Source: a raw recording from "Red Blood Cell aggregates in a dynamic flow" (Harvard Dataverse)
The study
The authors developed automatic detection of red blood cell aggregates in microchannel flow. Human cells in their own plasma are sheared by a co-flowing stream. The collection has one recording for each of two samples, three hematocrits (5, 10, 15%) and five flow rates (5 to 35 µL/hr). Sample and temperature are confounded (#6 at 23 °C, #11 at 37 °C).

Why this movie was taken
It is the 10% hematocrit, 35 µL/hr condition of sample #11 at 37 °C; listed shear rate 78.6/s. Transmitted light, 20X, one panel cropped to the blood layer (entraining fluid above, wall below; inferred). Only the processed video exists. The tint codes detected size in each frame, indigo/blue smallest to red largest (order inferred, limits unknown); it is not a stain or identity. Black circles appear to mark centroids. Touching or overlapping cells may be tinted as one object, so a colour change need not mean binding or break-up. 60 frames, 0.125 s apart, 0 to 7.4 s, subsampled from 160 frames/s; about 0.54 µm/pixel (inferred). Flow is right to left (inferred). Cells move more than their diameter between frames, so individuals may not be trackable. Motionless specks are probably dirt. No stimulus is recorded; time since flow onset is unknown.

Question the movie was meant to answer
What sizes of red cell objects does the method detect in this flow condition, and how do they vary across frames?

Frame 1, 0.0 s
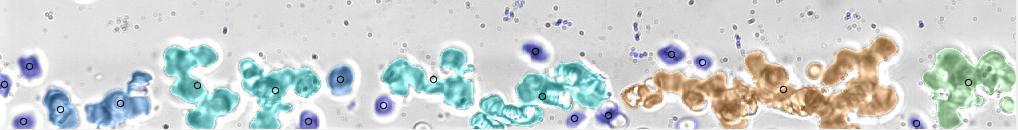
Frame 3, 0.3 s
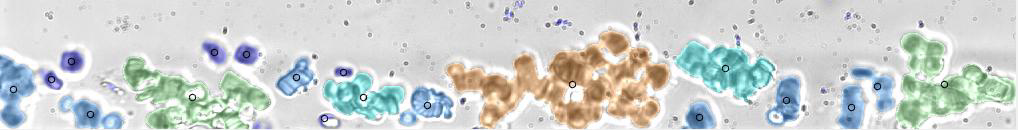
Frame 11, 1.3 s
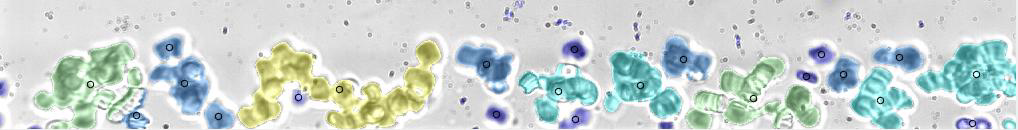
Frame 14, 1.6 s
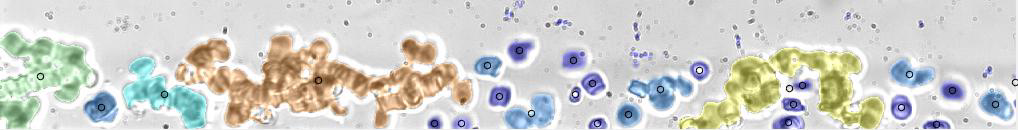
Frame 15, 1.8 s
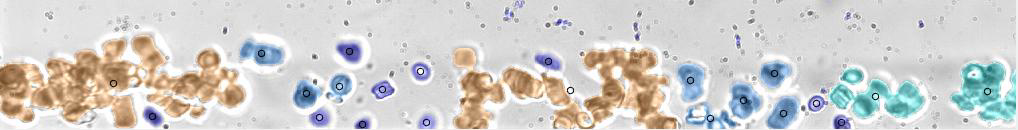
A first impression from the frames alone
Detected aggregate size fluctuates faster than the blood is replaced. Seen: large networks give way to mid-class clusters, and the reverse, in stretches whose cells should still be in view at 0.6-1 mm/s. Two abutting clusters at 6.6 s plausibly make up the network detected as one object at 6.5 and 6.8 s. Inference: networks may be loosely connected assemblies whose contacts open and close, or whose parts overlap intermittently while turning, within about 0.1 s. Flicker of the detector outline across plasma gaps is the main rival. If the contacts really are reversible at this rate, a single-frame size distribution describes transient connectivity rather than stable aggregates.

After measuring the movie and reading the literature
Red cell clumps regroup while crossing the view
In a slower film of flowing blood where clumps could be followed, 58 of 271 clump sightings had been counted as two or more clumps one frame later, partly because neighbouring groups of cells move apart and partly because the outlining software wavers; in the fast film under study only 6 of 51 large clumps clearly shrank this way.

Main limit first: in this movie cells outrun tracking, so whether contacts really open and close cannot be tested here, and the object-level test is mostly against frequent wholesale change. After removing two cases created by my own grouping, 6 of 51 large objects had no successor of 60% of their size, and 2 of 49 had no such precursor; the typical ratio was about one.

The series-level observation is better supported. Blood moves left by about 150-220 pixels per frame, slower near the bottom, so it stays in view for about five frames. Objects that merely scrolled through would give a lag-one autocorrelation of largest size of about 0.7-0.8; it is 0.44, with an interval just touching the predicted range. Other outline rules give 0.12-0.24. Of the named episodes, 2.9-3.1 s and 6.6-6.8 s are plausible, while the 6.5-6.6 s identification is wrong because the green clusters were upstream and largely out of view.

Two slower movies of the same sample allow following. In 15% blood at 10 µL/hr, 58 of 271 object sightings split and 69 of 273 came from mergers; in 10% blood at 7.5 µL/hr, 16 of 84 and 13 of 87. In the first, 43 of 57 splits lasted to the next frame and the pieces had moved apart more than parts of unsplit objects (5.1 against 3.1 pixels, p=0.001, overlapping). In the second, half rejoined at once and the motion test was negative with only six splits. A same-frame outline change of one or two pixels split 8-16% and 2-4% of objects, so flicker is a substantial contributor, especially in the first.

What is seen: regrouping of detected objects, some with real relative motion and gaps of about half a cell. What is inferred: shear and depth-dependent speed slide neighbouring rouleaux past each other. What is untested: adhesion against overlap in a deep channel, seen here only in projection through the authors' overlay. The statement covers two followable movies of one sample, with no non-aggregating control.

It is also largely known. The nearest paper I opened, PMC6053157 from the same group, says aggregates were seen to form and break apart under shear without systematic study, and that overlap biases sizes, hence averaging over frames. The methods paper itself was not readable. New is only a rough regrouping count and the comparison with replacement. The apparent in-plane shear of about 21/s (inferred) is below the listed 78.6/s and deserves a check.

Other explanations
(1) Mostly detector flicker, about 0.22. For: the same-frame outline change of 1 px splits 10/133 (15H_Q10), 1/45 (10H_Q7_5), 18/152 (main); 2 px splits 21/133, 2/45, 30/152. The 2 px level (16%) is close to the observed 21% in 15H_Q10, and 8 of 16 splits in 10H_Q7_5 rejoin at once. The detector also gives one tint to pieces separated by a halo. Against: 43 of 57 splits persist and pieces move further apart than controls in 15H_Q10; observed 19% against 2-4% in 10H_Q7_5.

(2) Entry and exit at borders alone, about 0.05. The scrolling model includes border cutting and predicts more persistence, but its range touches the bootstrap interval in the main movie and 15H_Q10.

(3) Overlap in depth with no contact breaking, about 0.3, nested in the best explanation. The authors report overlap of aggregates in different planes. Not separable in a projection.

(4) True adhesive contacts opening and closing within about 0.1 s, about 0.25, nested. Not excluded, not shown.

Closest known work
PMC6053157 (opened) is nearest: same laboratory, sample and colour-coded detection; reports forming and breaking under shear, overlap as a sizing error, averaging as remedy. Left as new: only a regrouping count in two movies and a comparison of size persistence with blood replacement.
PMC5355999 (passages opened): aggregate sizes in a bifurcation; calls aggregation reversible under shear. Differs: sizes, not lifetimes, in the passages read.
PMC9763627 (not opened; listing): model of cross-bridges in aggregation and disaggregation; a lead only.

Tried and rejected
Single-pair correlation gave ambiguous displacements, replaced by row-wise stacking. Cell tracking in the main movie was not attempted, as displacements spread over about 50-290 px. Counting unconnected parts per colour was unreliable for green, as yellow edges read as green. My 8 px grouping joined separate authors' objects in frames 18 and 38; those cases were removed and the series recomputed without grouping. The erosion null and the observed splits use different gap rules, so only rates are compared. Patch matching for relative displacement is noisy (control median 3.1-6.1 px) and used only matches above 0.4. 10H_Q20 and 5H_Q35 were not available. Could processing make the effect? Yes in part: projection through the channel depth can create contacts, the overlay is the authors' detector not raw data, cropping cuts large objects (18% of frames), and 8 frames/s subsampling hides intermediate steps. No temporal averaging is described for these overlays.

